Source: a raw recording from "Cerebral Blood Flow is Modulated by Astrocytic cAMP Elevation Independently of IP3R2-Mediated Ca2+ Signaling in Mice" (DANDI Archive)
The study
Astrocytes wrap the brain's blood vessels. The authors express bPAC, a bacterial enzyme that makes cAMP under blue light, in mouse cortical astrocytes by AAV, and ask whether raising astrocyte cAMP affects vessel diameter and whether any effect needs calcium release through IP3R2. Control mice, IP3R2 knockouts, startle and whisker stimulation serve as comparisons.

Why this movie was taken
It is one of many recordings collected to compare vessels before and after light in bPAC and control mice; it was not picked for what it shows. Female, 12 weeks, ketamine-xylazine anaesthesia; somatosensory cortex from above, one-photon macroscope. The metadata name an Itpr2 (IP3R2) mutant line; whether this animal is a knockout is unsure. Albumin-mScarlet labels plasma, so surface vessels are bright. Left: fluorescence. Right: smoothed change from the first 18 s (grey none, white +5%, black -5%); bright lines on both walls mean widening, dark lines narrowing, one of each movement. Blue light: 18.9-19.9 s; its camera leak can dim vessels. Bleaching can slowly brighten them. Excerpt of raw frames 231-830 of 1600, 4 averaged per frame (0.8 s), 0-119.2 s; sideways shifts corrected, broad brightness changes divided out. Scale not recorded.

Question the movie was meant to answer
Does the diameter of surface vessels change after the blue-light pulse and, if so, in which direction, when and in which vessels?

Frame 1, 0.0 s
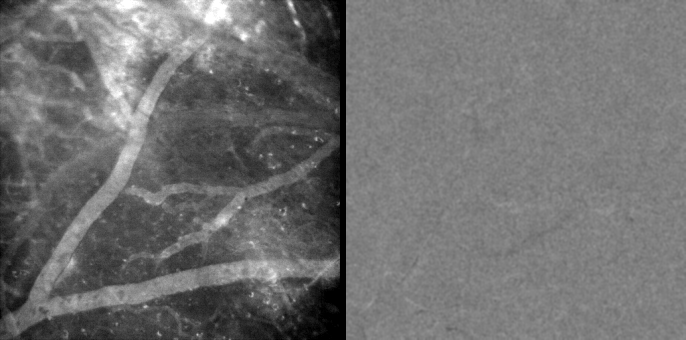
The surface vessels of the somatosensory cortex feed and drain the tissue below, and their calibre sets how much blood reaches it. Albumin-mScarlet fills the plasma, so the frame outlines each lumen but not the wall. Two wide trunks meet at one end of the field, and a thinner vessel between them forks into tapering branches. One trunk crosses a broad, faint, blurred vessel that lies outside the focal plane, above it in the dura or below it. Shape alone does not say which vessels are arteries and which are veins.

Arterial calibre depends on the tone of smooth muscle, which neurons, circulating signals and probably astrocyte endfeet adjust; veins have little muscle and change mostly passively. Blue light should make bPAC raise cAMP in astrocytes. The test is whether that alters smooth-muscle tone, and whether IP3R2-dependent calcium release is needed, though this animal's genotype is uncertain. The astrocytes, cAMP and calcium are not visible here; only the vessels report.

Before the light, the vessels are at resting calibre under ketamine-xylazine. The change map is almost uniformly grey, with only weak streaks along the forked vessel and near the trunks' junction. These are probably slight resting fluctuation or tissue movement, and none shows paired wall lines convincing enough to call a diameter change.

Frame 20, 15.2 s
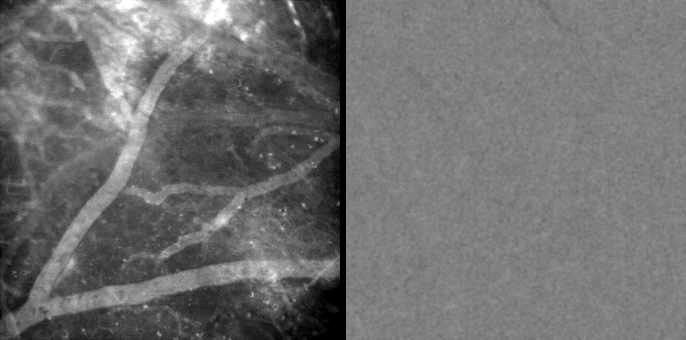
The vessels hold their average resting calibre through this stretch, still before the light, but the trunks' smooth muscle or internal pressure fluctuates around it. Both wide trunks narrow by about 1% at 4.8-8.8 s, with thin dark lines along parts of both walls, then widen by about 1.5% at 13.6-14.4 s, with faint bright lines on both walls of the lower-lying trunk and of parts of the crossing trunk. By 15.2 s they are back near baseline, while the forked vessel stays still.

Such a swing fits low-amplitude spontaneous vasomotion, which in anaesthetised mice is seen in cortical arterioles but hardly in venules (PMC10942987). A small pressure change shared by the joined trunks fits as well; brain movement fits poorly, because opposite walls move apart together. At 12.8 s a thin curved vessel near the trunks' junction brightens for a single frame, so the plasma content of such fine vessels can flicker without any light. The swing is a yardstick: a light-evoked response must exceed about 1.5%, outlast these few seconds and appear on both walls.

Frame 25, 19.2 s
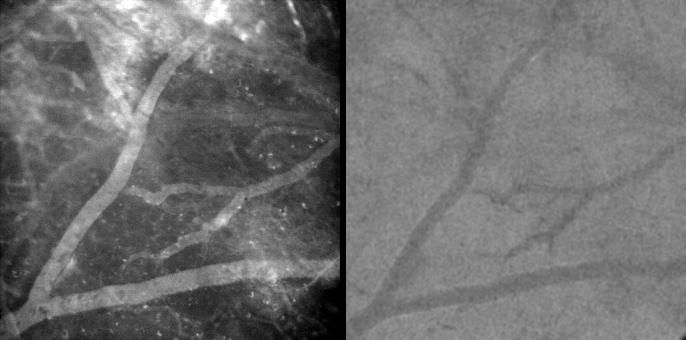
The blue pulse has just begun, so any bPAC in the astrocytes should now be starting to make cAMP, but the vessels have not yet responded. Both trunks, the forked vessel and its fine branches darken together in the change map within one frame. The darkening fills each lumen rather than tracing its two walls, and the plasma outlines keep their width. Smooth muscle would not narrow every vessel, including probable veins, in a fraction of a second, so this is the expected camera leak of the blue light and not constriction.

Just before the pulse, at 16.8-18.4 s, faint and mostly one-sided bright lines appear along both trunks, worth just under 1% of width. They stay inside the earlier resting swing, so the vessels enter the stimulus near baseline calibre. In neurons, cAMP signals peak 1-2 s after a brief bPAC flash (PMC8522238). If astrocytes are similar, any further delay would lie in the steps from cAMP through the endfeet to smooth muscle, so the real test starts once the light is off.

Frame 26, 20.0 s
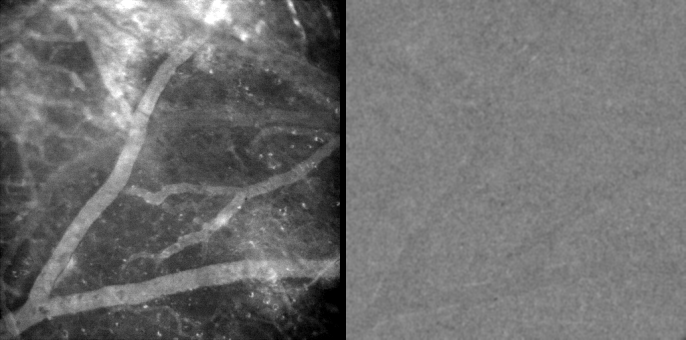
The vessels are still at resting calibre just after the pulse, with no visible response. The darkening that filled every lumen at 19.2 s has gone within one frame, as the light went off, leaving only a trace along the forked vessel. Smooth muscle could not contract and relax that fast in all vessels at once, which strengthens the reading of camera leak. What remains is a faint bright line along one wall of the lower-lying trunk and weaker traces on the crossing trunk. These are mostly one-sided and no stronger than the resting drift, so they do not show widening.

If the astrocytes express bPAC, their signal may only be starting: in other work bPAC stays active for many seconds after blue light ends, so cAMP could keep rising in the dark. Any effect would then have to pass from astrocytes to smooth muscle, so unchanged vessels this early say nothing yet for or against it.

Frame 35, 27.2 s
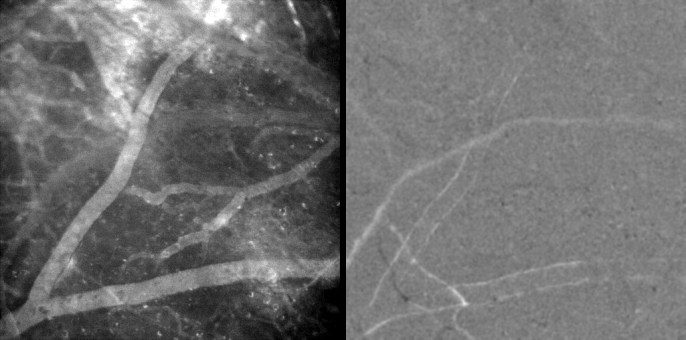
Both wide trunks begin to widen about 4-5 s after the light, passing the first part of the test. After near-baseline calibre at 22.4 s, faint wall lines appear at 24.0 s; by 24.8 s bright lines pair along parts of both trunks, and by 25.6-27.2 s the lumens are about 2.5% wider, beyond the resting swing. The forked vessel keeps its width, so the early response is selective.

Relaxing smooth muscle could widen arterial trunks, and the delay suits a signal relayed from astrocyte cAMP, but a passive pressure rise could also distend veins.

A separate set of vessels changes at the same time. A thin vessel crossing both trunks brightens abruptly from 24.0-24.8 s, while a curved neighbour well away from it dims. They lie too far apart for one vessel to have shifted, so plasma or red-cell content, or flow, has probably been redistributed between them. The broad, faint vessel they join brightens as a filled band at 24.8 s, is almost gone again by 26.4 s and returns by 27.2 s. Its band runs unbroken across the trunk, so it probably lies above, possibly in the dura. These on-off changes are too erratic to be dilation. Persistence of the trunks' widening is still untested.

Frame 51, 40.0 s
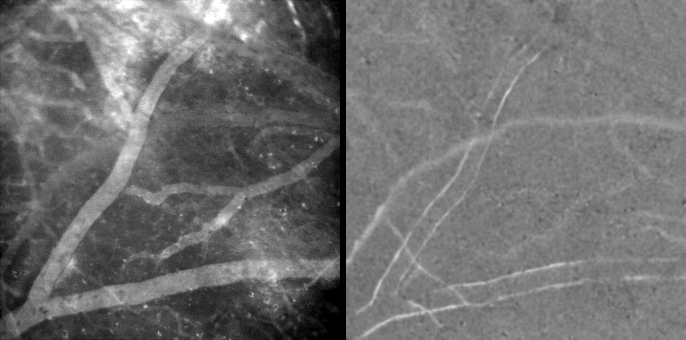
Both wide trunks stay widened through this interval, about 20 s after the light, so the response has outlasted the few-second resting swing. They are about 5% wider by 28.8-31.2 s, fall back to 3% at 33.6 s without returning to rest, and reach 5-6% at 39-40 s. The wall tone or pressure behind them therefore probably fluctuates around a new, wider calibre. Opposite walls move apart while the tissue between vessels keeps its place, so movement explains this poorly.

The forked vessel responds too, later and more gently. Its main branch starts to widen at about 29 s and gains roughly 2% by 40 s, on both walls and with no dip at 33.6 s. In awake mice, pial arteries dilate fast and strongly and veins more slowly and less (PMC4181491), so the trunks behave like arteries and this branch like a vein filling passively, although neither is identified. Beyond the branch point it only brightens as a filled band, without widening.

The broad, faint vessel now holds a steady, filled brightness from 28.8 s and ignores the trunks' dip, so it is under separate control, through plasma content, flow or focus.

Lasting astrocyte signalling could sustain relaxation, but without a control a spontaneous or pressure-driven change remains possible.

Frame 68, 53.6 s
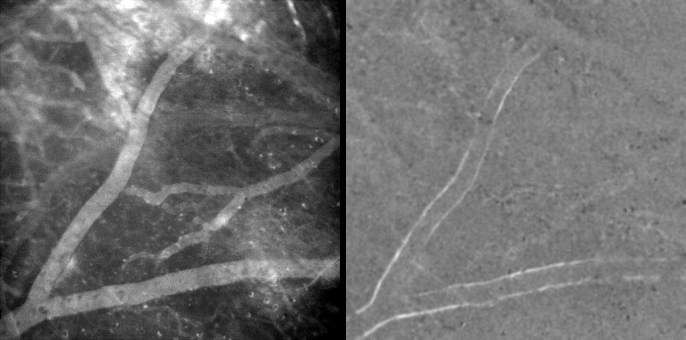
Both trunks remain dilated to 53.6 s, about 34 s after the light, at roughly 4.5-6% above rest and with no return toward baseline. Near the junction the crossing trunk shows mainly one wall, so a slight sideways shift or a tethered wall probably skews the signal there. Smooth muscle kept relaxed could hold this width, but a slow pressure change could too.

The forked vessel's main branch holds its smaller widening at about 2.5%, on both walls and without the trunks' swings, as a passively filled vein might. Its side branch shows adjacent bright and dark traces, which suggest slight displacement.

The broad, faint vessel behaves differently: its signal holds to 44.8 s, halves within one frame at 45.6 s and is nearly gone by 48.8 s. The thin crossing vessel that joins it dims at the same step, then fades more slowly and is still visible at 53.6 s. This reversal argues against bleaching and suggests that one connected vessel tree, possibly dural, changed its plasma content or flow, though a focus change remains possible. The trunks hold their width through this collapse, so the two events are separable.

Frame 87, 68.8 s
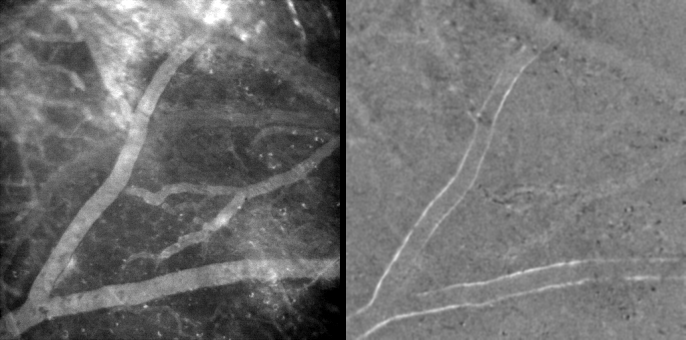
Both trunks remain dilated to 68.8 s, about 49 s after the light, while their calibre rises and falls around the wider level. They peak at about 7.5% above rest at 56.0 s, sink together to 4.5-5% at 62-64 s and recover to 6.5% by 68.8 s. Since 40 s the maxima have come 13-15 s apart, close to the 0.1 Hz vasomotion that anaesthetised mice show in arterioles but not venules (PMC10942987). That favours arterial trunks with active muscle, riding on a maintained dilation. Because the trunks move together, a shared pressure fluctuation is not excluded. Prolonged astrocyte cAMP signalling could sustain the dilation, but this recording cannot link it to astrocytes.

At the 56.0 s peak, both walls of the crossing trunk's far half brighten, which supports true widening over a sideways shift there.

The forked vessel's main branch is about 2.5-3.5% wider than at rest, with both walls displaced outward and much smaller swings than the trunks. Its lumen also brightens, perhaps from plasma content or bleaching. Its side branch keeps adjacent dark and bright traces, as slight displacement would give.

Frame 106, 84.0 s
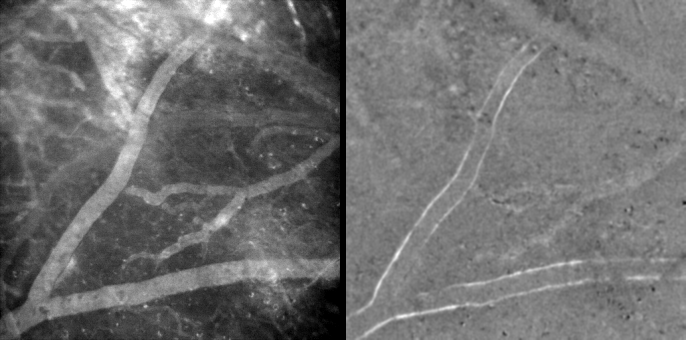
Both trunks reach their widest so far, 7-8% above rest from 76.8 to 84.0 s, about a minute after the light. They first narrow together at 72-73 s, to between 4 and 5%, then widen within about 4 s and hold a plateau. By 81.6-84.0 s both walls are clearly displaced along the crossing trunk's far half, so sideways shift explains little of the widening there.

The dip is shared by both trunks at nearly the same time and size. Muscle tone coordinated along connected arteries or a common pressure swing would each do this. The forked vessel's main branch follows the trunks' faster swings only weakly, which speaks against one pressure wave moving every vessel alike. In neurons, cAMP falls with a half-time near 10 s after a brief bPAC flash, whereas PKA activity after a related cyclase lasts about 10 min (PMC8522238). If astrocytes resemble them, cAMP alone would hardly bridge a minute, and slower steps downstream would have to keep smooth muscle relaxed. A spontaneous or sustained pressure change could also hold the trunks wide.

The forked vessel's main branch has widened further, to about 3.4%, on both walls, still slowly; beyond the branch point it brightens without widening.

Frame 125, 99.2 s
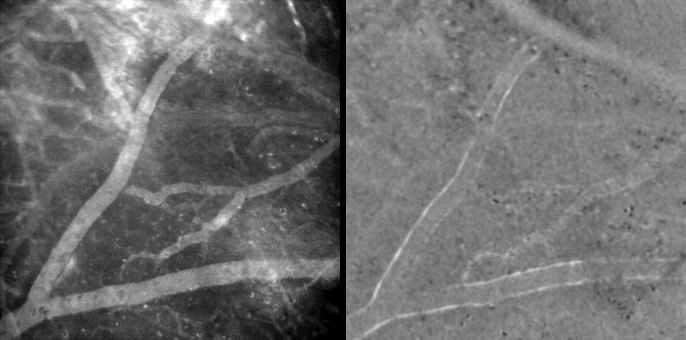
Both trunks lose more than half of their added width, from about 7% at 86.4 s to 3% at 92.0-94.4 s, most of it within about 3 s after 89.6 s. They recover to 4.5-5% by 99.2 s, about 79 s after the light, so they remain wider than at rest. The lower-lying trunk keeps paired wall lines, but in the crossing trunk the opposite walls have become faint, one near the junction and the other in its far part, so slight displacement again contributes there. The dip could be partial recovery of muscle tone, slow vasomotion or falling pressure.

The forked vessel's main branch moves the other way: it is at its widest, about 4%, while the trunks are at their narrowest since the response developed. One pressure change shared by all vessels would not do that, and neither would a general imaging drift. A compliant vein still filling slowly behind dilated arteries would, though its identity is a guess. Its terminal twig brightens from about 91 s.

A broad, faint vessel beyond the crossing trunk's far end, already brightening slowly, brightens further from about 90 s as a filled band and stays bright while the trunks recover. Its signal probably reflects plasma content, bleaching or focus rather than their dilation.

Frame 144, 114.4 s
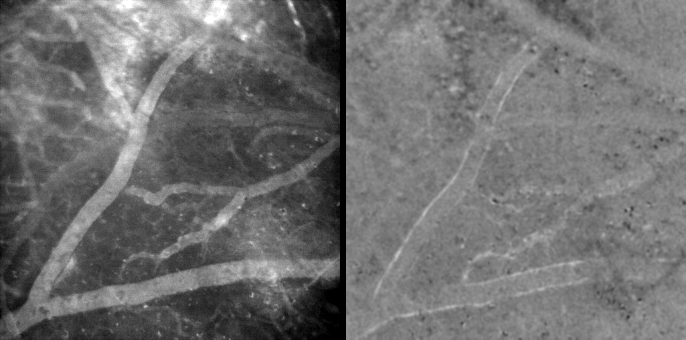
Both trunks widen again to just over 6% near 103-104 s, narrow together to about 2% by 112.0 s, and recover only to 3.5% by 114.4 s, about 94 s after the light. At the peak, the far half of the crossing trunk brightens along both walls, which supports real dilation there. At 112.0 s its wall lines are faint and the lower-lying trunk's are thin: both have come close to the range of the resting swing without clearly reaching it. This peak is lower than the plateau of about 7.5% before 87 s and this trough lower than the one at 92-94 s, so muscle tone may be returning, with slow vasomotion on top. A falling, fluctuating pressure in the trunks would look similar. The uneven spacing of the dips argues against a strictly regular rhythm.

The broad, faint vessel crossing the trunk brightens slightly as the trunks narrow, again out of step with them; plasma content or focus could explain this. The forked vessel's main branch keeps most of its widening, a little over 3%, and does not share the trunks' collapse, so its calibre is governed differently. Its twig remains bright as a filled band.

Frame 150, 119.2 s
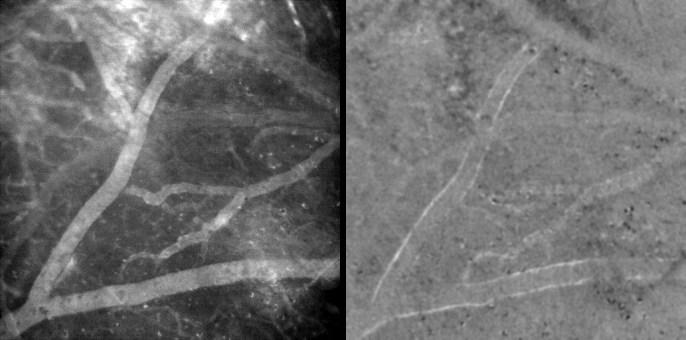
Both trunks stay wider than at rest as the excerpt ends, about 99 s after the light, and the dip at 112.0 s did not become a return to baseline. They recover to nearly 5% at 116.8 s and slip back to about 4% by 118.4-119.2 s. The lower-lying trunk and the far half of the crossing trunk show both walls, which supports real widening. Near the junction the crossing trunk brightens mainly along one wall, so slight displacement still contributes there. The last three maxima have fallen from about 7.5 to 6 to 5%, so the dilation is probably receding slowly through its fluctuations, as it would if muscle tone were returning.

The forked vessel's main branch is still about 3% wider, with its terminal twig slightly fainter.

Overall, the trunks dilate within 4-5 s of the light, peak about a minute after it and are only partly recovered at the end; the forked branch follows later, less and more smoothly. Astrocyte cAMP relaxing smooth muscle could explain this if the trunks are arterial, with the branch a passively filling vein. One recording, without a certain genotype, cannot exclude spontaneous or pressure-driven change, nor test the need for IP3R2.

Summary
Surface arteries set cortical blood supply through smooth-muscle tone, which neurons, circulating signals and probably astrocyte endfeet adjust; veins change mostly passively. Albumin-mScarlet shows only the lumens, so astrocytes, cAMP and calcium stay unseen. Before the light, two joined trunks swung by about 1-1.5% (narrower at 5-9 s, wider at 13.6-14.4 s). At 19.2 s every lumen darkened and recovered within one frame, fitting camera leak rather than constriction. Both trunks began to widen at 24.0-24.8 s, about 4-5 s after the pulse ended, on both walls. They were about 5% wider by 29 s and 7-8% at 77-86 s, with shared dips at 33.6, 62-64, 72.8, 92-94 and 112.0 s, and still about 4% wider at 119.2 s, with declining peaks. The forked vessel's main branch widened from about 29 s, slowly, to about 4% near 90 s. Arterial trunks relaxed by astrocyte cAMP signalling, with a vein filling behind them, is a plausible reading, but spontaneous or pressure-driven dilation is not excluded.

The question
Partly answered. After the pulse both wide trunks dilate, with no constriction below rest, and the forked vessel's main branch dilates later and less; beyond its branch point no widening is clear. Slight displacement skews the crossing trunk's signal near the junction, where one wall dominates. In two control-mouse recordings, the vessels measured stayed within about 2% of rest after the same pulse, and trunks of similar width in one of them within about 1.5%, which makes the light alone a less likely cause. Other bPAC recordings varied: one showed a similar early dilation, one a brief widening followed by narrowing, and a second recording of this mouse only small changes, one of which began before the light. Vessel type, calibre in micrometres, the causal role of astrocyte cAMP and any need for IP3R2 cannot be settled without markers, scale, larger groups and genotype.

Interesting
1. A one-second pulse precedes dilation lasting at least 95 s that has only partly receded. In neurons, cAMP after a brief bPAC flash halves in about 10 s, but PKA activity after a related cyclase lasts about 10 min (PMC8522238), so slower downstream steps could sustain it; confidence is high in the duration, low in the cause. Image cAMP and PKA sensors in astrocytes alongside diameter, record until recovery, and repeat in light-only controls.

2. The trunks dilate fast and swing together every 10-20 s, while the forked vessel's main branch widens about 5 s later, smoothly, and is widest when the trunks dip at 92-94 s. Fast, large arterial and slow, small venous dilation (PMC4181491), and vasomotion in arterioles but not venules (PMC10942987), suggest artery-like trunks and a vein-like branch; confidence is high that they differ, moderate on why. Identify vessels by flow direction and a smooth-muscle marker.

3. A broad, faint vessel, possibly dural, and a thin vessel joining it brighten at 24-29 s. The broad one collapses at 45-49 s, the thin one fades over some 15 s, and the trunks stay wide. A related fine vessel had flickered before the light, at 12.8 s. Plasma content or flow in a separate circulation may change; confidence is moderate in the separation, low in mechanism, because focus could contribute. Depth-resolved two-photon imaging with line-scan flow would test this.

